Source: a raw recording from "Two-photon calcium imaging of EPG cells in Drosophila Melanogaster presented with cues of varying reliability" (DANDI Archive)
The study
The authors image EPG neurons, the head-direction (compass) cells of the Drosophila central complex, to ask how cue reliability shapes the head-direction signal and how cues are combined and learned. EPG axons tile the protocerebral bridge, a handlebar-shaped row of glomeruli; each half maps the full circle of directions.

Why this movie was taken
It is one of many recordings, not chosen for what it shows. A head-fixed adult female (fly 68, 60D05/GCaMP7f) walks on an air-supported ball while a bright stripe rotates in open loop, independent of her turns; its speed, direction and position are not in the file. GCaMP7f brightens with calcium. The bridge runs across the frame. Top: fluorescence. Bottom: rise above each pixel's 20th percentile in the clip; leftover brain movement also shows there. Two-photon, mean of 12 planes (no depth information), 2 volumes averaged per frame, about 0.22 s apart, 0-29.88 s. Rotated, possibly mirrored; rigid motion correction, smoothing, fixed contrast; bleaching uncorrected. Scale not recorded. Cumulative heading (degrees) every 1 s, 0-27 s: 0 -5 -12 -24 5 4 6 52 52 53 53 53 52 52 51 47 23 4 -20 -27 -26 -114 -149 -171 -173 -175 -174 -191.

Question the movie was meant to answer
Where along the bridge is EPG activity over time, and does it change with the fly's turning or while she is not turning?

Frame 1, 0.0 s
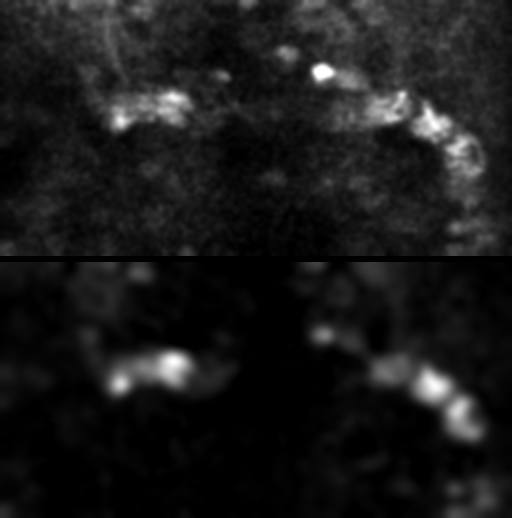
EPG neurons carry the fly's compass. In other work, each receives input in one wedge of the ellipsoid body and sends its axon to a glomerulus of the protocerebral bridge. A single bump of activity in the ring therefore appears twice in the bridge, once per half. Recurrent excitation and broad inhibition, partly through Δ7 neurons, hold the bump together. PEN neurons shift it when the fly turns, and ring neurons anchor it to visual cues through plastic inhibitory synapses. Here the stripe ignores her turning, so self-motion and vision can disagree, and the bump may follow either, or a compromise.

At the start, the EPG population already holds a localized signal in both halves, as expected for the paired bumps. In the half whose lateral arm is seen curving away, calcium is raised most in two neighbouring glomeruli well out along the arm, with a weaker rise just medial to them. In the other half, a short stretch is active, strongest at its medial end. The spot nearest the midline is brightest in raw fluorescence but only modestly above its own baseline, so it is probably bright at rest too. One frame cannot say which cue set this position, and zero heading is only a reference.

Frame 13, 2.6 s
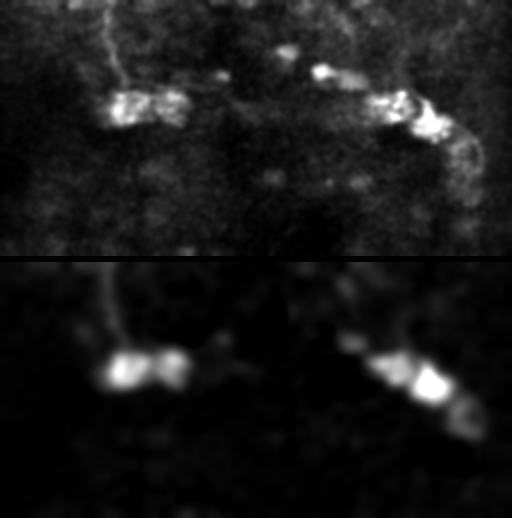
The EPG bump slides along the bridge by less than one glomerulus, and its two copies move in step. In the half with the curving arm, the most lateral active glomerulus loses calcium while its medial neighbour gains, and the one between stays strongest. In the other half, the balance tips from the medial to the lateral active glomerulus. Medial in one half and lateral in the other is the same direction across the bridge, as expected if one bump in the ring drives both. The tilt builds gradually, with the largest step at 1.7-2.2 s.

The fly meanwhile turns slowly, to between -12 and -24 degrees. A glomerulus spans about 45 degrees in other work, so the size fits PEN neurons pushing the bump by self-motion. The rotating stripe could also be dragging it, and this stretch cannot separate them. The neurite running to the less curved half brightens along with that half's lateral glomerulus, so it may belong to EPG cells now recruited, though slight brain movement after the first frame may contribute.

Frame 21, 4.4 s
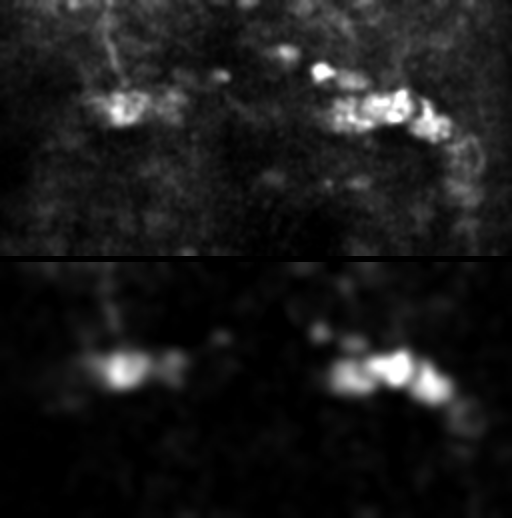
The EPG bump keeps travelling the same way along the bridge, although the fly has reversed her turn. In the curving half, a glomerulus that was silent at 2.6 s gains calcium from about 3.5 s, just medial to the active pair. By 4.4 s the peak has passed to the pair's medial member while the lateral member fades, a shift of about 0.7 glomerulus. In the other half, the medial glomerulus fades and the lateral one now dominates, with only a faint spread beyond it, so the copies still agree in direction but not in strength.

Heading swings from -24 to about 5 degrees between 3 and 4 s. Self-motion alone should have pushed the bump back, so it cannot easily explain both stretches. The rotating stripe is probably dragging the bump through ring-neuron input, although calcium lag and coarse heading samples leave room for doubt.

The neurite stays bright with the lateral glomerulus beside it until about 4.1 s and dims only partly by 4.4 s, so it may still belong to those cells.

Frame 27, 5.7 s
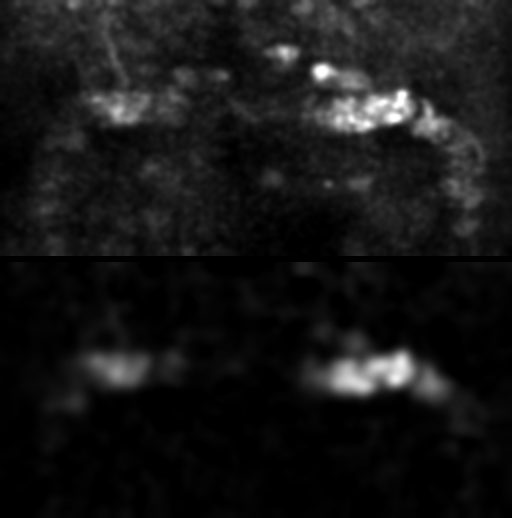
The EPG bump moves again in the same direction, now while the fly's sampled heading stays at 4-6 degrees. It first holds its place until about 5.2 s. In the curving half, the lateral active glomerulus then loses calcium, falling most between 5.5 and 5.7 s, while the medial one rises to match the middle one and a faint signal appears medial to it. In the other half, the dominant glomerulus dims and activity evens out toward its lateral edge, with a weak rise in the next glomerulus out. The copies therefore still agree in direction, by roughly half a glomerulus.

A shift without net turning supports the rotating stripe as the driver, although internal drift or a brief turn between heading samples remains possible. The pause followed by a quick shift may mean recurrent excitation resists the visual pull before yielding.

The patches look dimmer in both halves, but relative to each glomerulus's own resting level the peaks fall by only about a tenth. Activity is mostly passing into glomeruli with dimmer labelling, so this is weak evidence for a weaker bump.

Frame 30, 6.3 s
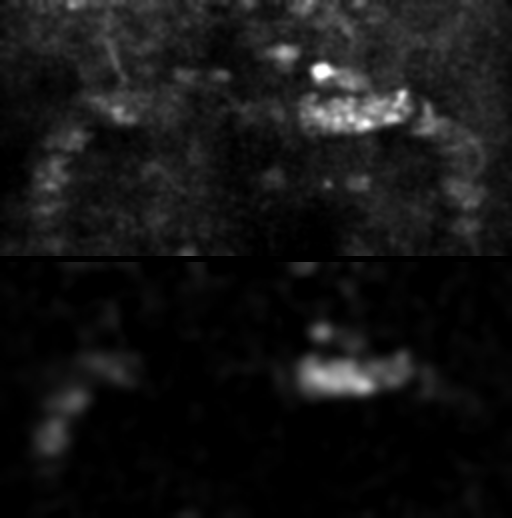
The EPG bump now travels faster, about one glomerulus in 0.65 s, still in the same direction. In the half first called curving, the most lateral active glomerulus falls nearly silent and the old middle peak dims, mostly after 5.9 s, while the faint medial glomerulus rises to join the strongest one. In the other half, the former peak fades as calcium climbs in the next glomerulus out, then in the one beyond it. This ordered recruitment suggests a slide through neighbouring EPG cells rather than a jump. It also shows that this half curves too: my "less curved" label reflected silent outer glomeruli.

The slide starts before 6 s, with sampled heading still near 5 degrees, so the stripe probably began it. The fly turns 46 degrees between 6 and 7 s, so self-motion could add to the last frames.

Raw brightness stays lower, yet the newly recruited glomeruli rise about 2.5-fold above rest, as strongly as the earlier peaks, so the moving bump has not weakened. The spot beside the newly active medial glomerulus brightens after 5.9 s and is possibly a neurite of recruited EPG cells.

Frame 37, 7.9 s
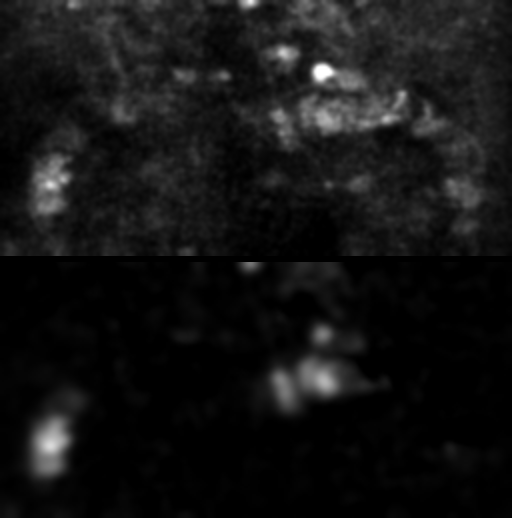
The EPG bump first holds its place, then slides about one glomerulus further in the same direction while the fly keeps still. Little changes until 6.8 s. At 7.0 s calcium rises briefly in glomeruli on the trailing side of both copies, possibly a broad pulse of drive or slight brain movement. From 7.4 s the half first called curving loses its lateral part and gains a narrow glomerulus close to the midline, while the other half shifts to the outer glomeruli of its arm.

Sampled heading is 52-53 degrees at 7 and 8 s, so this shift again points to the rotating stripe, though internal drift remains possible. The hold overlaps the second containing the 46-degree turn, so my suggestion that turning added to the slide gains no support; self-motion may even have opposed the visual pull.

Both copies end more compact, and the outer-arm copy brightens, probably as recurrent excitation and inhibition re-form the bump. A faint rise at the curving half's far end, expected if the map wraps around, fades by 7.9 s.

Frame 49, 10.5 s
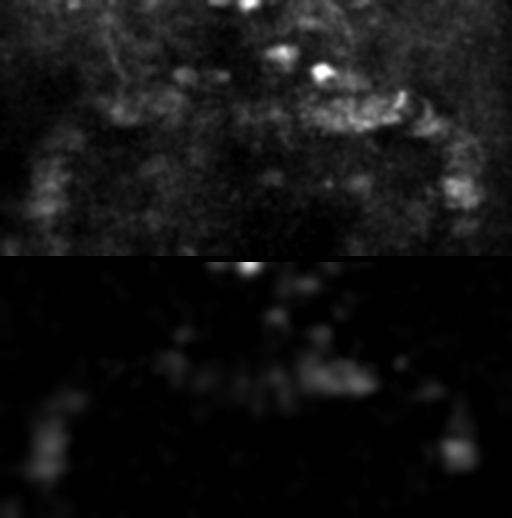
The EPG bump first holds, leaning about half a glomerulus further the same way, then steps back by a similar amount, weakens and spreads, all while the fly stands still. Until about 9.4 s the outer-arm copy stays compact and bright. In the half first called curving, the larger active patch dims beside the narrow glomerulus near the midline, and faint calcium appears medial to it.

From 9.6 s the narrow glomerulus fades and calcium returns to glomeruli on its lateral, trailing side, strongest at 10.0 s. The outer-arm copy dims at its far end and regains its trailing glomerulus, so both copies lean backward together. By 10.5 s this half's far lateral end lights up, after a weak start near 9.2 s, and faint signal appears in medial glomeruli of the other half. Both are where a bump moving onward should reappear if the map wraps around.

Activity now lies both ahead of and behind the old position, so this is not a clean slide. With sampled heading at 52-53 degrees, turning is an unlikely cause even of the backward step. Perhaps visual drive is shifting or weakening, loosening the bump.

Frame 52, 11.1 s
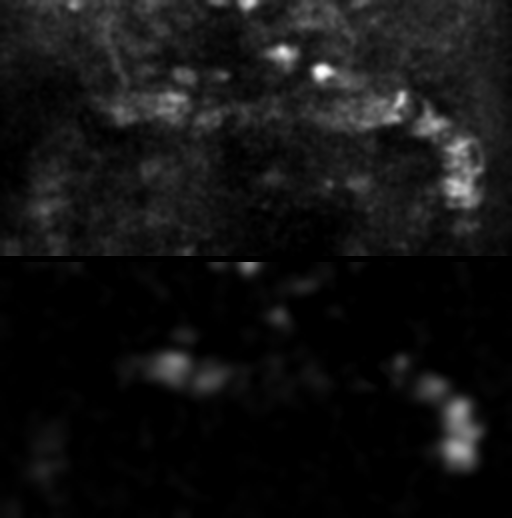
The EPG bump re-forms two to two and a half glomeruli further on, roughly a quarter to a third of the wrapped map, while the fly stands still. The two old patches, next to the midline in the half first called curving and on the other half's outer arm, dim in place together. In the first half, the far lateral glomerulus, already active, brightens, and its medial neighbours join by 11.1 s. In the other half, the two most medial active glomeruli rise from 10.5-10.9 s.

The patches seem to cross to opposite ends of each arm, but in other work the innermost glomerulus of one half and the outermost of the same half carry neighbouring directions, so the real step is short. Old and new sites are active together near 10.7 s, so this is more a cross-fade than a simple slide. The recruitment order still fits onward travel around a wrapped map. Losing the old site as the new one grows fits broad inhibition allowing one winner.

Sampled heading stays at 53 degrees, so visual drive is the likelier cause, though a spontaneous jump is possible. The bump is now a little over one glomerulus short of its opening position, nearing a full circuit, far more than the fly's net turning explains.

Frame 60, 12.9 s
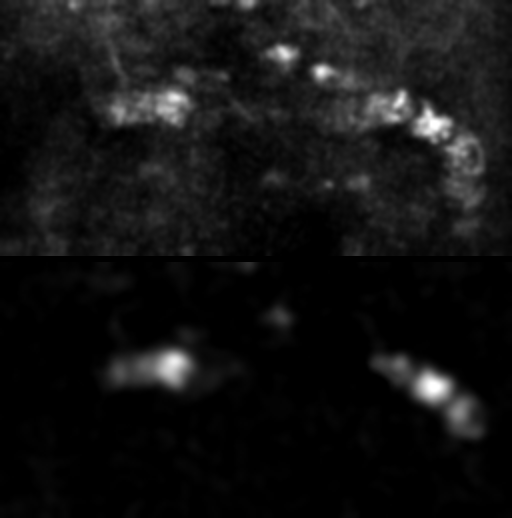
The re-formed EPG bump strengthens at its peaks and slides about one glomerulus further in the same direction while the fly stands still. In the half first called curving, the far lateral glomerulus dims from about 11.8 s and the peak passes inward from its neighbour to the third glomerulus by 12.2-12.6 s, with weaker calcium rising medial to that by 12.6 s. In the other half, the medial glomerulus fades, the middle one brightens in place, and activity extends laterally. Unlike the preceding cross-fade, this is an orderly handover between neighbours.

Sampled heading stays at 52-53 degrees, so the rotating stripe remains the likelier driver, though internal drift is possible. The pattern now resembles that of the first second, suggesting a full circuit in roughly 12 s, about 30 degrees per second, against just over 50 degrees of net turning.

The bump narrows as it moves, so displacement does not itself loosen it, and recurrent excitation with inhibition may be concentrating activity. Each peak still reaches only about 70% of its rise in the opening seconds, so drive to the population may be lower while she stands still.

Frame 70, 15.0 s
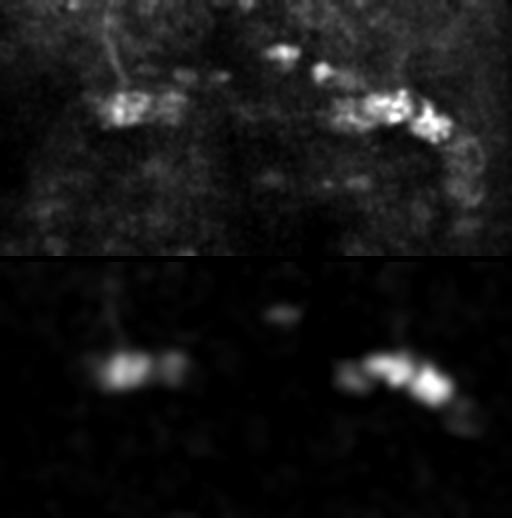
The EPG bump creeps onward in the same direction, by about one glomerulus in 2 s, while the fly barely turns. In the half first called curving, the peak glomerulus stays bright as its lateral neighbour fades by about 13.5-14.0 s. Its medial neighbour then gains calcium and nearly matches it by 15.0 s, when the next medial glomerulus also lights up. In the other half, the medial peak dims steadily and the lateral one takes over by about 13.7 s.

Heading changes only from 52 to 47 degrees, so the stripe still looks like the likelier driver, though drift remains possible. The persistent peak fits recurrent excitation holding active cells while visual input recruits those ahead. This pattern resembles that near 3.8 s, about 11 s ago, so the circuit of roughly 12 s is holding although she has turned about 50 degrees in between.

The neurite above the newly dominant glomerulus brightens along with it, supporting the pairing of the two, though it may carry only some of those cells.

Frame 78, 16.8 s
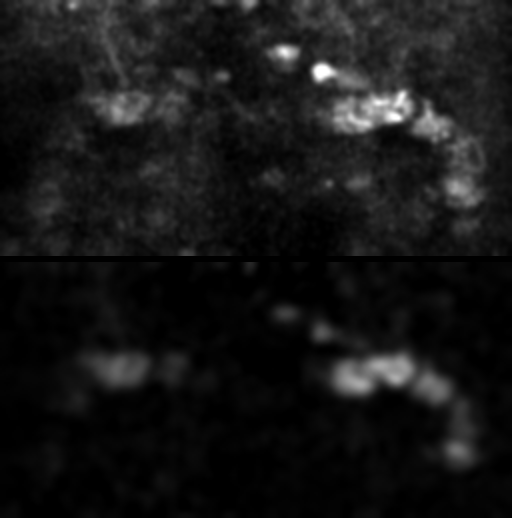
The EPG bump leans about half a glomerulus further in its usual direction by about 15.5 s, then nearly stalls and broadens as the fly starts turning. In the half first called curving, the lateral active glomerulus loses calcium throughout, while the medial one rises to match the middle one by about 16 s. In the other half, the dominant glomerulus dims almost in place, with only faint spread onto the outer arm.

Heading falls from 47 to about 4 degrees between 15 and 17 s, so self-motion and stripe now both have a say. The turn could be holding the bump back. However, it also paused at this same place from 4.4 to 5.2 s, when she was not turning, so a feature of the visual map or of the network is at least as likely. The individual peaks drop, but calcium summed over the bridge does not, so the bump is spread rather than lost.

Calcium also rises at the curving half's far lateral end, clearly by 16.6 s, without a strong partner in the other half. It may be early wraparound recruitment or loosened inhibition.

The spot beside the medial glomerulus again brightens as that glomerulus is recruited, as at 6.3 s, supporting its reading as a neurite of those cells.

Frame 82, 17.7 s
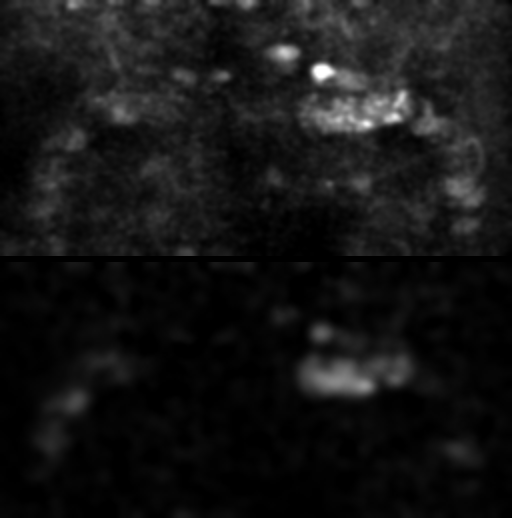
The EPG bump now makes the move it had only leaned toward, sliding about one glomerulus in its usual direction in under a second. In the half first called curving, calcium appears in a new medial glomerulus from 17.0 s and strengthens to 17.7 s, while the lateral glomerulus fades and the former middle peak dims. In the other half, the old peak fades in place as calcium rises along the outer arm, so the copies agree. The outer-arm copy looks weaker, but its rise relative to rest matches the other copy's.

Heading falls from 4 to -20 degrees between 17 and 18 s, a rate like that of the preceding stall, so turning rate alone does not set bump speed. The pattern resembles 6.3 s, about 11 s ago, in line with the earlier return intervals. Then too a pause was followed by a quick slide, at about 55 degrees per second against roughly 65 now, and the fly was first still and then turning the other way. The rhythm of pause and slide therefore belongs to this place in the circuit, probably to the stripe's position, more than to her turns.

The far lateral signal fades, favouring transient loosened inhibition over the wraparound I suggested.

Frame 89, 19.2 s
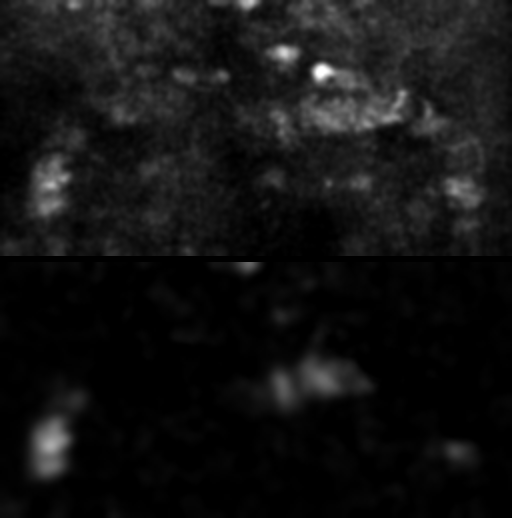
The EPG bump completes its slide by about one and a half more glomeruli in the usual direction and tightens as the fly's turn winds down. In the half first called curving, the lateral active glomerulus falls silent by 18.1 s. The narrow glomerulus near the midline stays faint until 19.0-19.2 s, then brightens. In the other half, calcium climbs along the outer arm from 17.9 s and is strong and compact by 19.2 s. Around 18.8 s activity briefly spreads back to the trailing side, as at 7.0 s. The brain shows no matching sideways movement, so a broad pulse of drive at this stage of the circuit is possible.

Heading slows, from -20 to -27 degrees between 18 and 19 s, so continued travel again favours the stripe.

The pattern resembles 7.9 s, about 11 s ago. The far lateral end also relights from 18.3 s and persists, dimmer, at 19.2 s; this time wraparound recruitment is plausible again, so my preference for loosened inhibition was premature.

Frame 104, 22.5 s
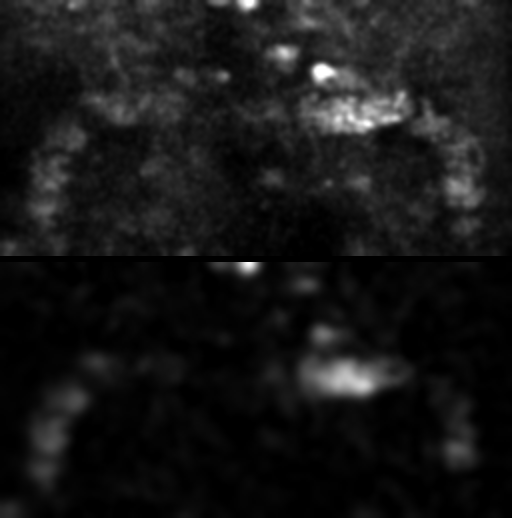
The EPG bump moves back by nearly one and a half glomeruli as the fly turns hard, its largest reversal so far. Until 20.3 s it only leans further in its usual direction: the narrow glomerulus near the midline gains on its lateral neighbour and the far lateral signal fades. From 20.9 s that neighbour brightens and activity spreads laterally, while the narrow glomerulus is nearly silent by 22.5 s. The outer-arm copy holds until about 21.8 s, then dims and spreads medially, so the copies agree.

Heading falls from -26 to -149 degrees between 20 and 22 s, so PEN-driven self-motion may be pushing against the stripe. However, a backward lean of about half a glomerulus occurred at this same stage near 10 s, while she stood still, so the turn may only have enlarged a step that has another cause. If negative turns push this way, the positive turns near 3-4 and 6-7 s should have aided the usual motion, correcting my suggestions that they opposed it.

Calcium summed over the bridge also climbs by over a third, peaking near 21.5 s. In other work EPG activity grows with rotational speed (PMC12724720), so this probably reflects the turn itself. A renewed far lateral rise suggests the bump is still unsettled.

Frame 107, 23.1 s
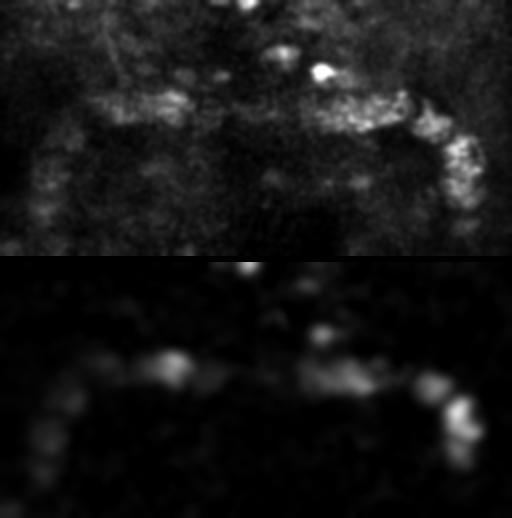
The EPG bump stops creeping and relocates by about half the map within roughly 0.4 s, as the fly's hard turn ends. Until 22.7 s the old pair holds. At 22.9 s calcium starts rising on the lateral arm of the half first called curving and in the medial glomeruli of the other half. By 23.1 s these dominate while both old patches fade in place. The glomeruli between are not recruited in order, so this resembles the 11.1 s cross-fade, though that step was shorter, because this time the bump had first backed further away. Some overlap is probably slow GCaMP7f decay, and winner-take-all inhibition would explain the switch.

Again the far lateral glomerulus was active first, and its medial neighbour now overtakes it, so that renewed rise was probably the seed of a competing bump.

The bump now lies where it was at 12.2 s, about 11 s ago, although heading is near -171 rather than 52 degrees, favouring the stripe recapturing the compass. However, delayed catch-up with the turn could also produce it, since a half-map jump leaves direction ambiguous.

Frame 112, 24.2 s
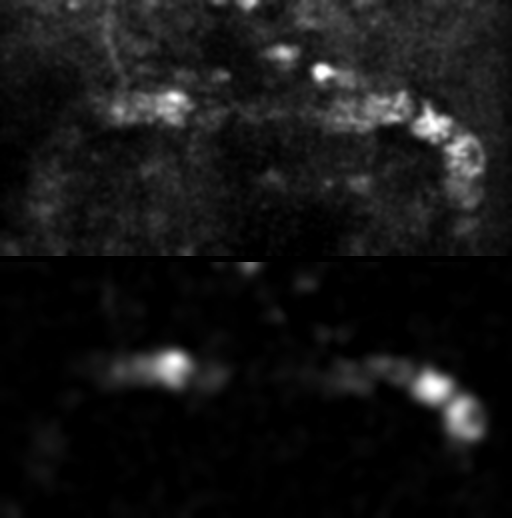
The relocated EPG bump wins outright, then resumes its usual slide while the fly stands still. In the half first called curving, the old medial patch is mostly gone by 23.6 s, and the other half's outer-arm remnant also fades, as expected if broad inhibition and GCaMP7f decay finish the switch. The most lateral active glomerulus then dims. The glomerulus just medial to its neighbour climbs steadily and becomes the peak by 24.2 s, when the next one in begins to light. In the other half, the medial glomerulus strengthens until about 23.8 s, then calcium rises lateral to it, so the copies agree.

Heading changes only from -171 to -173 degrees. Delayed catch-up with the negative turn should not drive motion in the usual direction, so the stripe has probably recaptured the bump, though the jump itself stays ambiguous.

The spot beside the old medial patch fades with it, further supporting its identity as a neurite of those cells.

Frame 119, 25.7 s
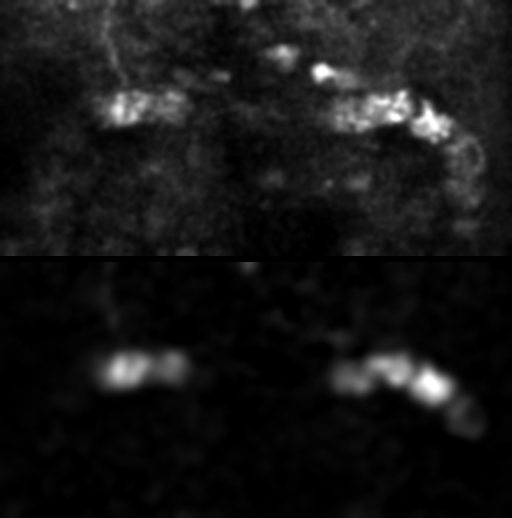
The EPG bump keeps sliding in its usual direction, by about one glomerulus, while the fly stands still. In the half first called curving, the most lateral active glomerulus loses calcium steadily from about 24.9 s and is faint by 25.7 s. The peak stays where it is, its medial neighbour strengthens, and the next one in rises clearly only in the last frame. In the other half, the medial glomerulus fades until the two are about equal at 25.3 s, and the lateral one dominates by 25.7 s, so the copies agree.

Sampled heading stays between -173 and -175 degrees, so the stripe again looks like the driver, though internal drift is possible. Similar activity occurred near 15.0 s, when heading was 47 degrees. Nearly the same bump position at headings about 220 degrees apart argues against a fixed self-motion compass.

The neurite above the newly dominant glomerulus brightens slightly with it, as at 15.0 s, again supporting that pairing.

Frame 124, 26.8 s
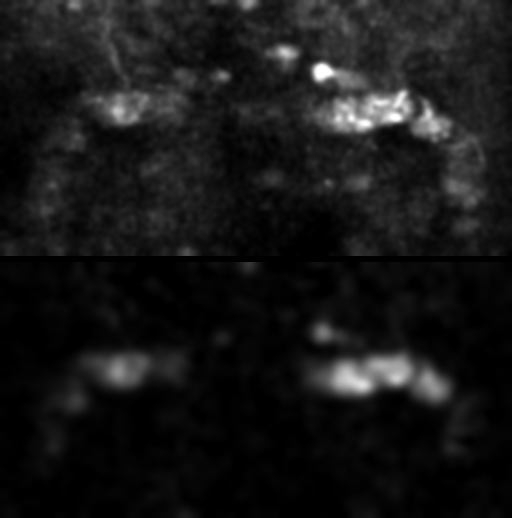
The EPG bump slides about one glomerulus further in its usual direction, and its recruitment remains orderly. In the half first called curving, the lateral peak holds until about 26.2 s, then loses calcium as the middle glomerulus becomes strongest near 26.4 s. The next medial one climbs throughout to match or slightly exceed it by 26.8 s, with faint activity ahead. In the other half, the old peak dims almost in place while weak calcium appears along the outer arm from 26.4 s.

Heading goes from -174 to -191 degrees between 26 and 27 s. If negative turns push the bump backward, as suggested at 22.5 s, this small one did not stop it, so visual drive probably still dominates.

The outer-arm copy was also weak at this stage near 6.3 and 17.7 s, so uneven labelling or sampling there may explain it better than the cue conflict I invoked. The medial spot brightens a third time with its glomerulus, reinforcing the neurite reading.

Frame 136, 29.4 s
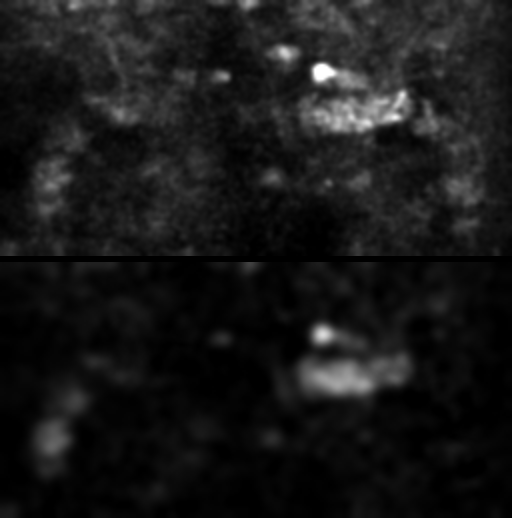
The EPG bump nearly stalls for about 1.5 s, then slides most of a glomerulus further in its usual direction. In the half first called curving, the lateral active glomerulus dims and the faint medial one strengthens until about 28.1 s. At 28.6 s the lateral one brightens again. It is nearly silent by 29.4 s, when activity centres on the two medial glomeruli. In the other half, the old peak persists until 29.0 s, then collapses as the outer arm lights up, so the copies agree.

Heading samples end at 27 s, so turning could explain the stall or the slide. However, the bump also stalled and then slid quickly at nearly this stage near 4.4-6.3 s and 15.5-17.9 s, with the fly still at the first stall and turning at the second. A cause tied to the stripe's position is therefore likelier, such as a stretch of the visual map that pulls weakly until recurrent excitation yields.

Raw signal falls in the curving half during the shift, partly because activity enters dimmer glomeruli. The medial spot brightens as activity moves medially, again fitting a neurite of those cells.

